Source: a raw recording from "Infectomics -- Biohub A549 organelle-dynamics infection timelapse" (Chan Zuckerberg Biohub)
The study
Live A549 human lung adenocarcinoma cells carrying fluorescent reporters are filmed in 3D on Mantis, a combined label-free and light-sheet microscope. With this marker pair, 81 fields were filmed in each of three wells: uninfected (B2), Dengue virus at MOI 5 (B3) and Zika virus at MOI 5 (B4).

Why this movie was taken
It is one field of the uninfected control, with no virus or vehicle added, for comparison with the infected wells. It was not chosen for what it shows and may be uneventful. Left: fluorescence, green = CAAX-mScarlet (plasma membrane), magenta = H2B-IFP (nucleus). Right: label-free phase of the same field, one plane. 0.260 µm per pixel; 11 frames, 120 min apart, from 5 h to 25 h after the other wells were infected (taking the archive's 'hours post perturbation' as the first frame). The fluorescence is a projection that may not span the whole cell depth, shown at fixed contrast with gamma 0.7; the brightest parts can saturate. Bleaching, drift and focus are uncorrected. Fields of one well can overlap, so they are not independent replicates.

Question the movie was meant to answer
How do the shape, arrangement, number and nuclei of uninfected A549 cells behave over these 20 h, as a baseline for the infected wells?

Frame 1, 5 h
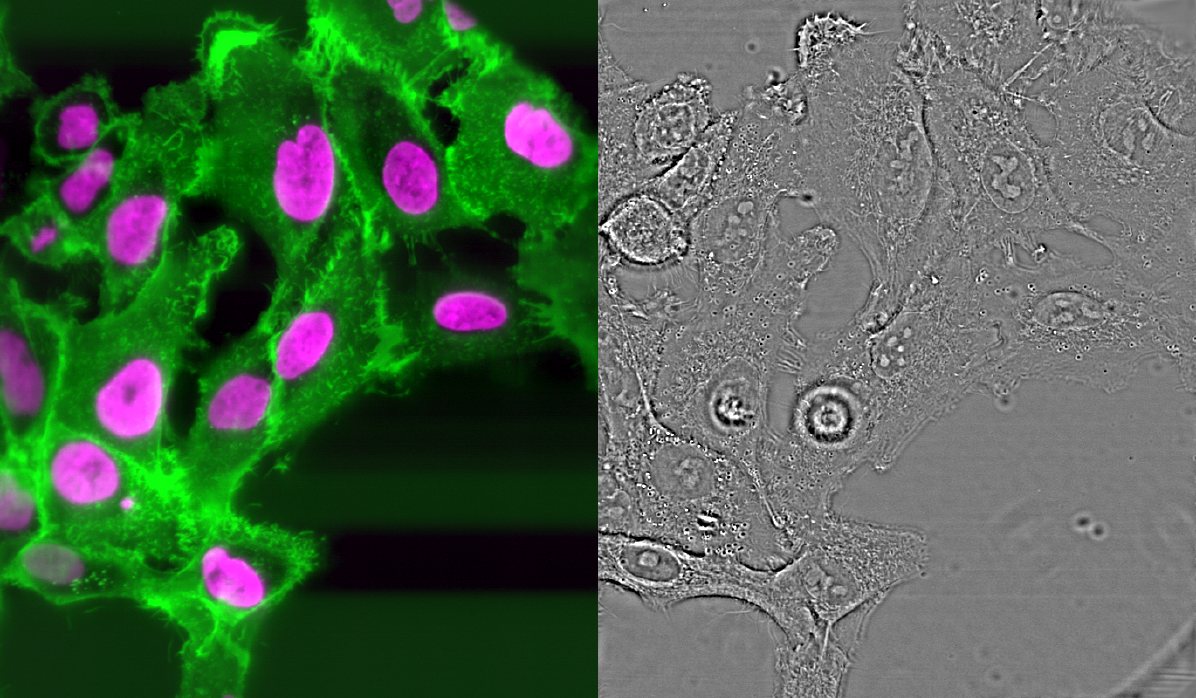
These are A549 cells, a lung adenocarcinoma line with epithelial origins that spreads, crawls and divides on the substrate. CAAX-mScarlet is held in the plasma membrane by its lipid anchor, so it outlines edges, protrusions and contacts. H2B-IFP is built into nucleosomes, so it reports nuclear shape, chromatin condensation and division. With no virus added, the film asks how much migration, proliferation and spontaneous death occur anyway, the baseline against which Dengue or Zika effects must be judged.

At 5 h the cells form a loose, subconfluent sheet with internal gaps and a large cell-free area beside it. Most are flat and well spread, with smooth interphase nuclei and, in phase, distinct nucleoli. Short membrane projections stud their surfaces, and one cell at the upper margin carries a dense, fringed edge, probably an actin-driven ruffle, while broad thin lamellae border the open space. Two round, ringed bodies about 12–15 µm across lie over spread cells in phase, one directly on a nucleus. Neither shows H2B or CAAX of its own in the projection, so they are probably dead cells or large cell fragments resting on the sheet.

The nuclei already vary: some are notched or lobed, H2B brightness differs between cells, and a small H2B body beside one nucleus could be a micronucleus or a chromatin fragment. At the left, a rounded cell holds small, compact, irregular chromatin; one frame cannot separate mitosis from death. Such irregularities therefore need no infection.

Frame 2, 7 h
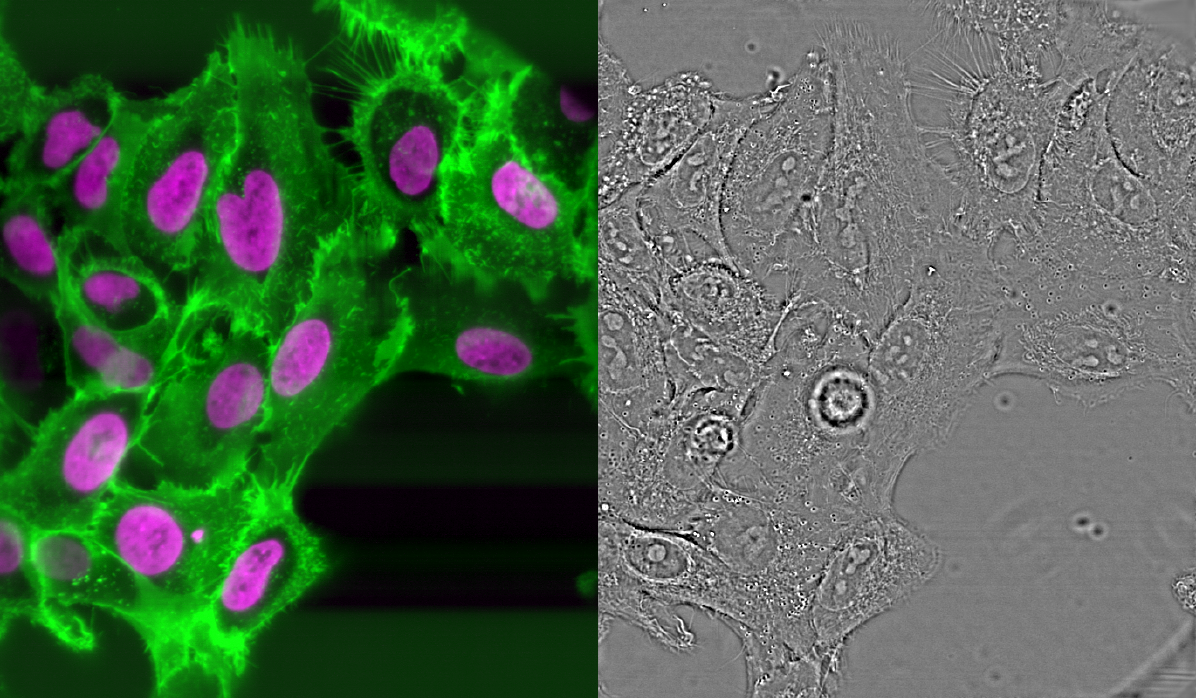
The cells are rearranging quickly, and one has probably divided. The rounded cell with a compact chromatin bar at 5 h is gone, with no shrunken remnant. Small interphase nuclei now lie close by in flat or flattening cells, which favours mitosis over death. Anaphase fell between frames and neighbours also moved, so I cannot assign the daughters with confidence.

The cells around the central gap have largely closed it by spreading and shifting. The cell with the notched nucleus has moved about 19 µm and kept its notch, so that shape is stable over 2 h. One neighbour has withdrawn its long blunt protrusion as its nucleus moved away, and it has carried one of the two round, ringed bodies with it, so that body adheres to the cell rather than floating free. Contacts are also being lost: a new gap in the upper sheet is crossed by fine membrane threads, probably retraction fibres left as adhesions released.

The small H2B body has travelled roughly 20 µm beside the same nucleus, which supports a micronucleus in that cell rather than loose debris.

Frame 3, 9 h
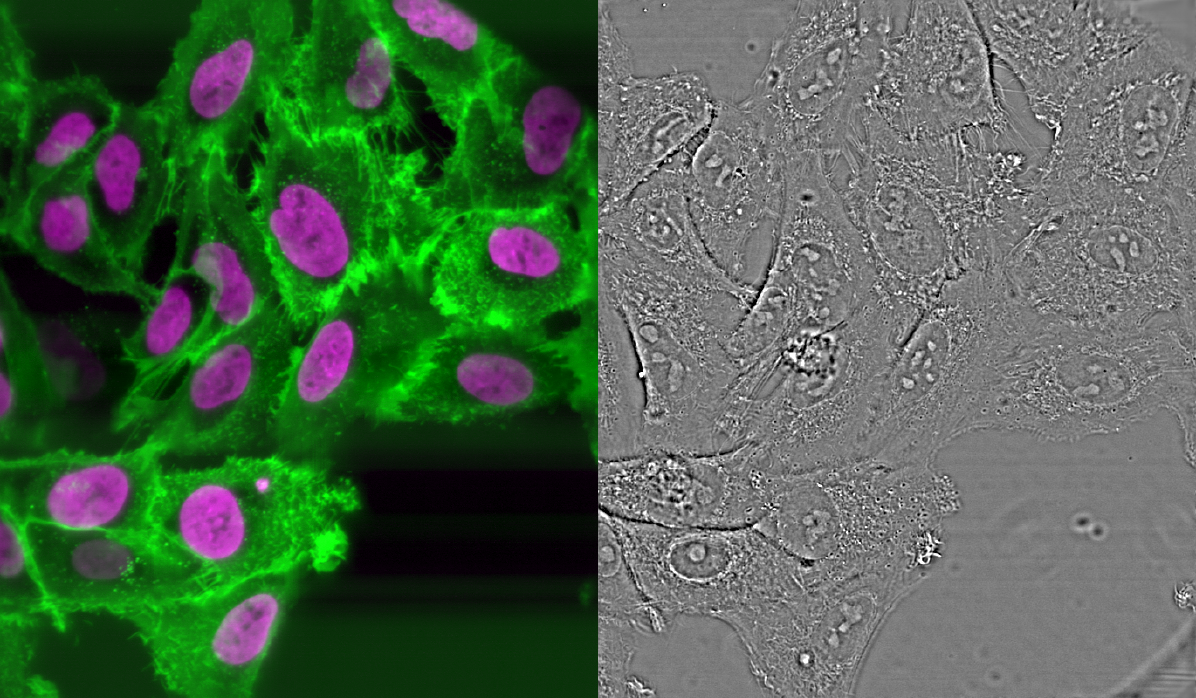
The cells exchange neighbours in this interval, and two of them have probably begun to take up dead material. The two round, ringed bodies that lay on the sheet at 7 h are gone, and a coarse, granular cluster now sits beside the nucleus of each cell that carried one. Engulfment and breakdown fit best, since airway epithelial cells can ingest apoptotic cells [PMC7448217], though fragmentation on the cell surface is possible. No mitotic figure or condensed dying nucleus is in view.

The upper gap has largely filled: the notched-nucleus cell moved roughly 15 µm into it, keeping its notch. Several other nuclei shifted by similar distances, though some neighbours cannot be matched across 2 h.

Cells bordering the open area are advancing unevenly. The right-hand one has extended its flat margin about 10 µm into it. The micronucleus-bearing cell has taken over the frontal position its neighbour left, and its bright, folded edge suggests active ruffling. The H2B body moved with it, further supporting a micronucleus.

The dark patch at the left is not simply bare substrate: phase shows a cell whose H2B and CAAX signals are dim, probably from weak reporter expression, though depth may contribute. Another nucleus is strongly curved, perhaps squeezed by its crowded neighbours, so bent nuclei also belong in the uninfected baseline.

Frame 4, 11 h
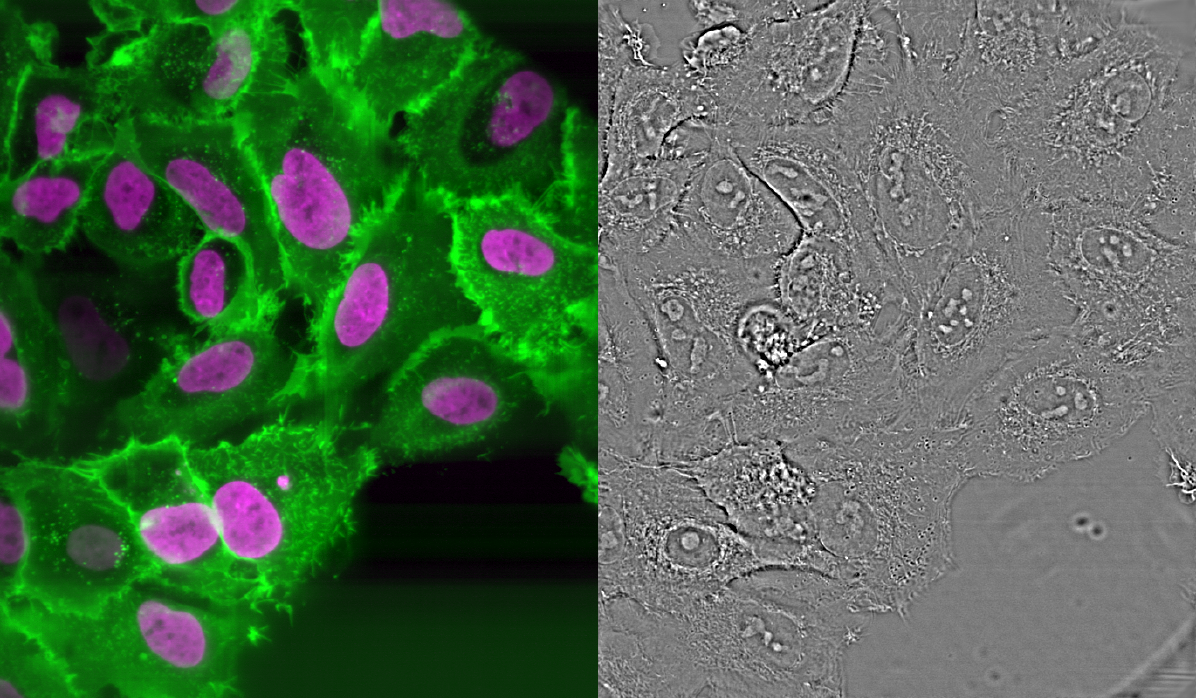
The sheet is closing its internal gaps as cells slide past one another. Where membrane threads crossed the upper gap at 9 h, CAAX-labelled cell surface now covers most of the space. The notched-nucleus cell has moved about 8 µm further in, still notched, while a smaller gap has opened below it.

The strongly curved nucleus probably became the long, nearly straight one about 22 µm away, which has a similar area. If so, its bend was reversible, which fits squeezing by neighbours; the notch looks more intrinsic. The next nucleus now sits in a narrow cell ringed by bright membrane. Its chromatin is uncondensed, so this is probably a compact interphase cell, not mitosis or death.

At the open area, the right-hand cell has advanced 5–10 µm. The micronucleus-bearing cell has lost its folded ruffles but keeps a broad lamella and the H2B body. A neighbour's nucleus has travelled about 25 µm to abut its nucleus, bringing the granular cluster that replaced the smaller round body. A few tiny H2B specks now lie within that cluster, so some of the material is probably chromatin from a dead cell. No mitotic figure is visible.

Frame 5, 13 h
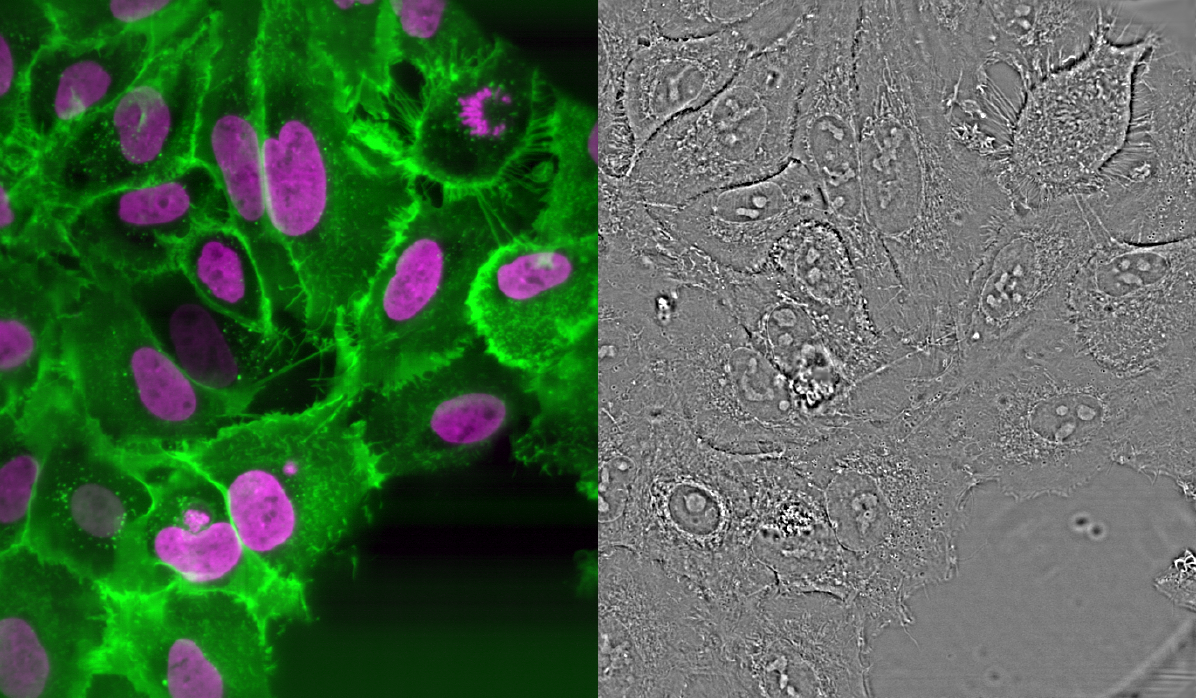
The cell near the upper right has entered mitosis, giving this film its first clear mitotic figure. At 11 h it was flat with a smooth interphase nucleus; now its H2B is gathered into a knobbly, curved mass, and phase shows no nuclear outline or nucleoli. This fits prometaphase, with the envelope probably broken down. The cell has pulled in its margins as cortical tension rises, leaving straight membrane fibres that probably mark retained adhesions to guide its re-spreading.

Beside the micronucleus-bearing cell, the neighbour's smooth nucleus is now deeply indented around a small H2B-positive body that coincides with the phase-granular cluster. A faint CAAX-labelled ring surrounds this body, where only scattered H2B specks lay at 11 h. An engulfed apoptotic fragment in a membrane-bound vacuole, pressing on the nucleus, is therefore favoured, though a nuclear fragment of the cell's own cannot be excluded.

The dim cell's nucleus has apparently travelled about 28 µm inward, beside the second granular cluster and a newly opened gap spanned by membrane threads. The bright-ringed cell is less narrow and still uncondensed, supporting interphase.

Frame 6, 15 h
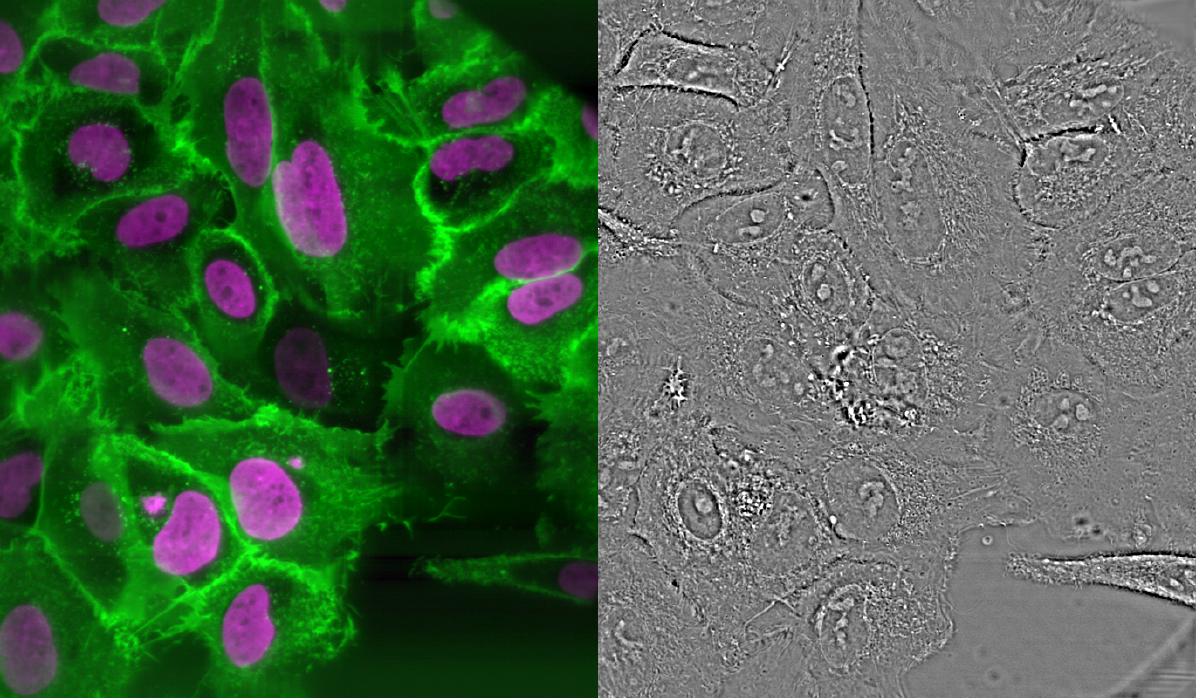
The mitotic cell has very probably completed division within this 2 h interval. Two smooth nuclei with visible nucleoli occupy its place, about 14 µm apart, and a sharp boundary separates their cell bodies. Chromatin has decondensed and nucleoli have returned, so the prometaphase figure at 13 h was not a stalled mitosis. The second close pair, below them, is probably not a division: a nearby cell has vanished from its old position, so it likely moved about 32 µm to join its neighbour.

The indented nucleus is now shallowly bean-shaped, and the H2B fragment has moved away, still with the phase-granular cluster. This supports reversible pressing by a separate body, probably ingested debris. The micronucleus persists next door.

The dim cell has moved about 27 µm into the gap with its granular material, replacing the membrane threads. Cells are also filling the open area, which has roughly halved: the lower margin advanced up to about 20 µm, and a slender cell has extended in from the right.

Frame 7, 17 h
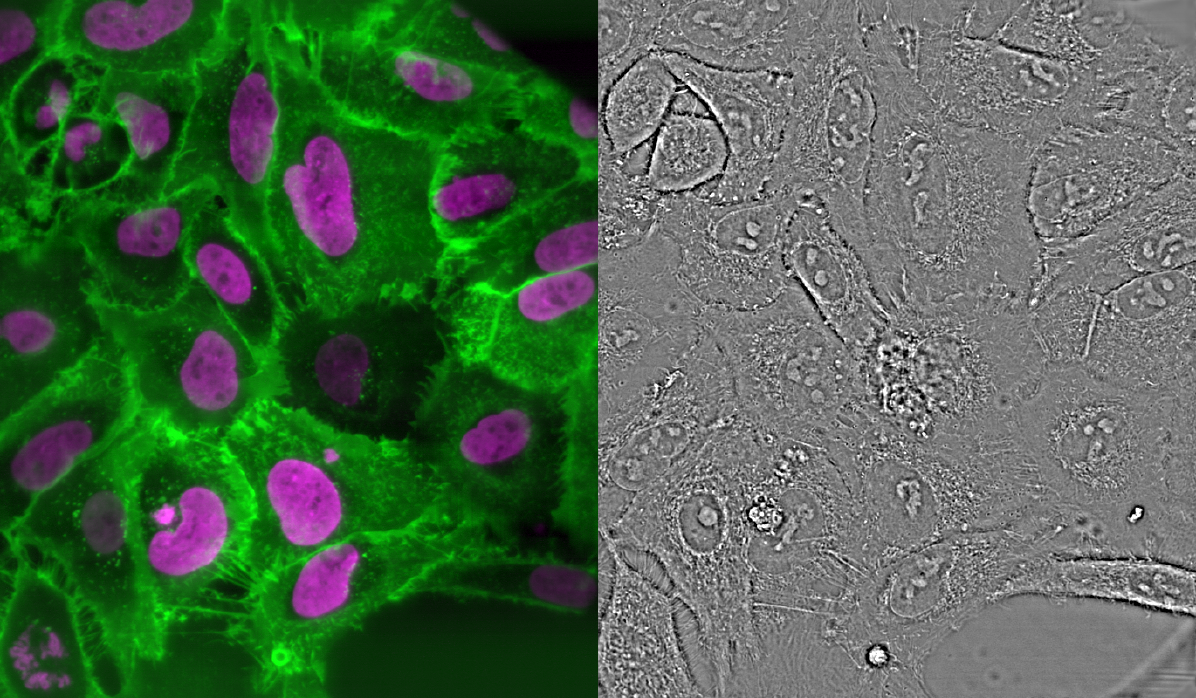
Division dominates this interval. At the upper left, two swollen, rounded cells now press against each other, each holding a small, irregular H2B mass, with no clear nucleoli in phase. They are probably newly separated daughters in late telophase or early G1; which of two neighbouring cells was the mother is unclear. At the lower left, a smooth nucleus has been replaced by separate, condensed, strand-like H2B clumps around a clear centre, while its cell pulls in from fibres anchored around it. Individual chromosomes coming free of the nuclear envelope in prometaphase explain this best; dying nuclei usually break into smooth, compact balls.

The earlier pair has separated from about 14 to 32 µm, strengthening the case that they are daughters, now re-spreading and migrating.

The bean-shaped nucleus again curves deeply around the H2B body and granular cluster, supporting repeated, reversible pressing. Below, a neighbour has moved about 23 µm, leaving membrane threads and showing a pinched nuclear tip. The micronucleus persists. The lower sheet and the slender cell have met, shrinking the open area.

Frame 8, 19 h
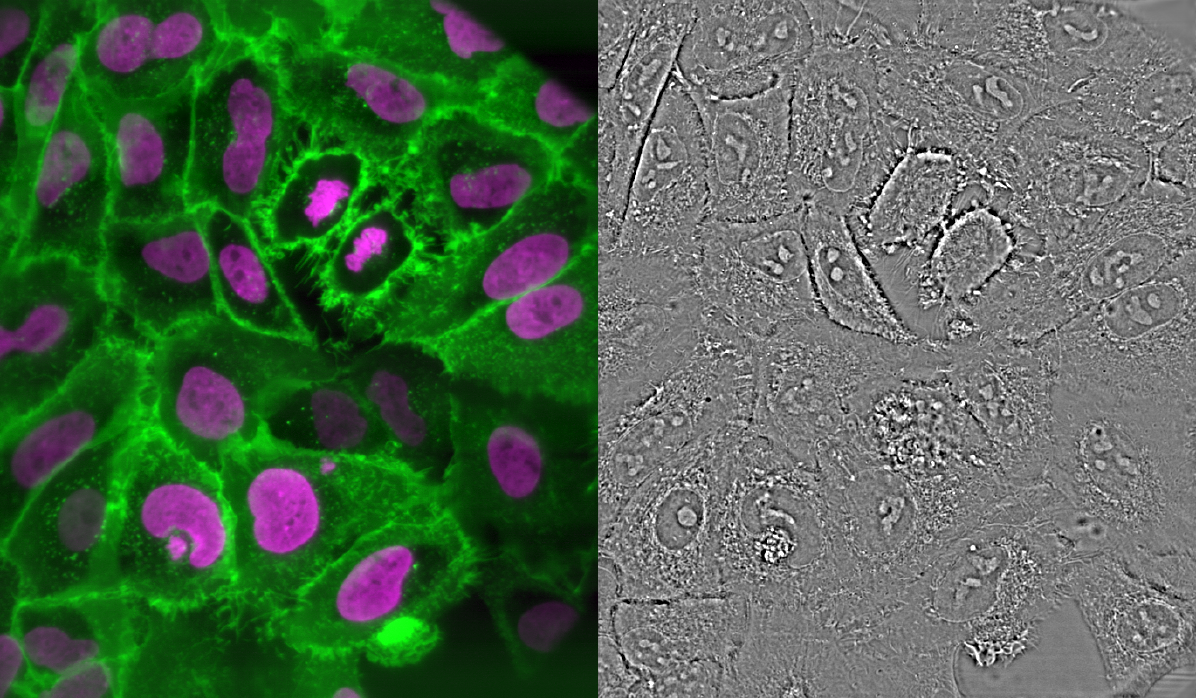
Division again dominates, and the outcomes of several earlier events are now readable. The notched-nucleus cell has very probably divided: its large nucleus is gone, and in its place two compact H2B masses about 17 µm apart sit in separate, rounded cell bodies. This fits late anaphase or telophase with cytokinesis well advanced, so the persistent notch did not prevent mitosis. Pulled-in margins have left bare substrate and membrane fibres.

At the upper left, the rounded pair has flattened and regained smooth nuclei with nucleoli, as expected of newly divided daughters. At the lower left, smooth nuclei replace the scattered H2B clumps, so that cell was in prometaphase and not dying.

The dim cell now has an equally dim neighbour across a membrane boundary, and their nuclei are smaller than its single nucleus was. Rapid division is likely; an immigrant is less so, since no spare dim cell lay close by at 17 h. Elsewhere, pinched nuclei without condensed chromatin need not be dividing.

The curved nucleus still wraps the H2B body and granular cluster, and the micronucleus persists. The open area keeps shrinking; a bright membrane mass at its edge may be a ruffle or attached debris.

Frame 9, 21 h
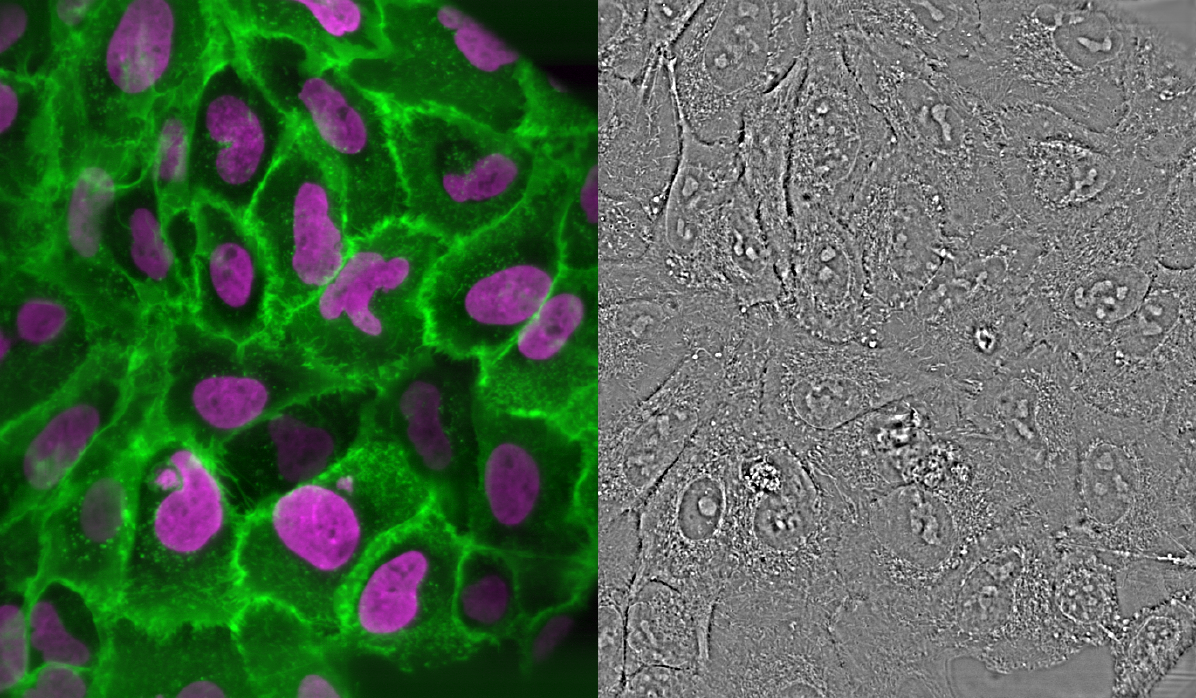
The former notched-nucleus cell has completed division, and its probable daughters have re-entered interphase and spread, covering the bare substrate around them. Both nuclei have decondensed, now about 19 µm apart, but one is elongated and the other strongly lobed, with several separate arms. The envelope probably re-formed around an uneven chromosome mass or is being squeezed; either way, an odd nuclear shape can follow an uninfected division. No mitotic figure is obvious.

The dim nuclei have separated from about 16 to 33 µm, consistent with daughters migrating apart. The micronucleus-bearing cell has pushed between them, and part of the granular material now lies beside its H2B body, so ingested debris becomes a rival explanation for that body. Against this, no CAAX ring is seen around it, unlike the body next door.

In the curved nucleus, the H2B body and granular cluster have moved from the lower side to the upper left, and the indentation has moved with them, strengthening the case for local pressing. The bright membrane mass at the open edge is gone, so it was transient or detached, and cells continue to fill that space.

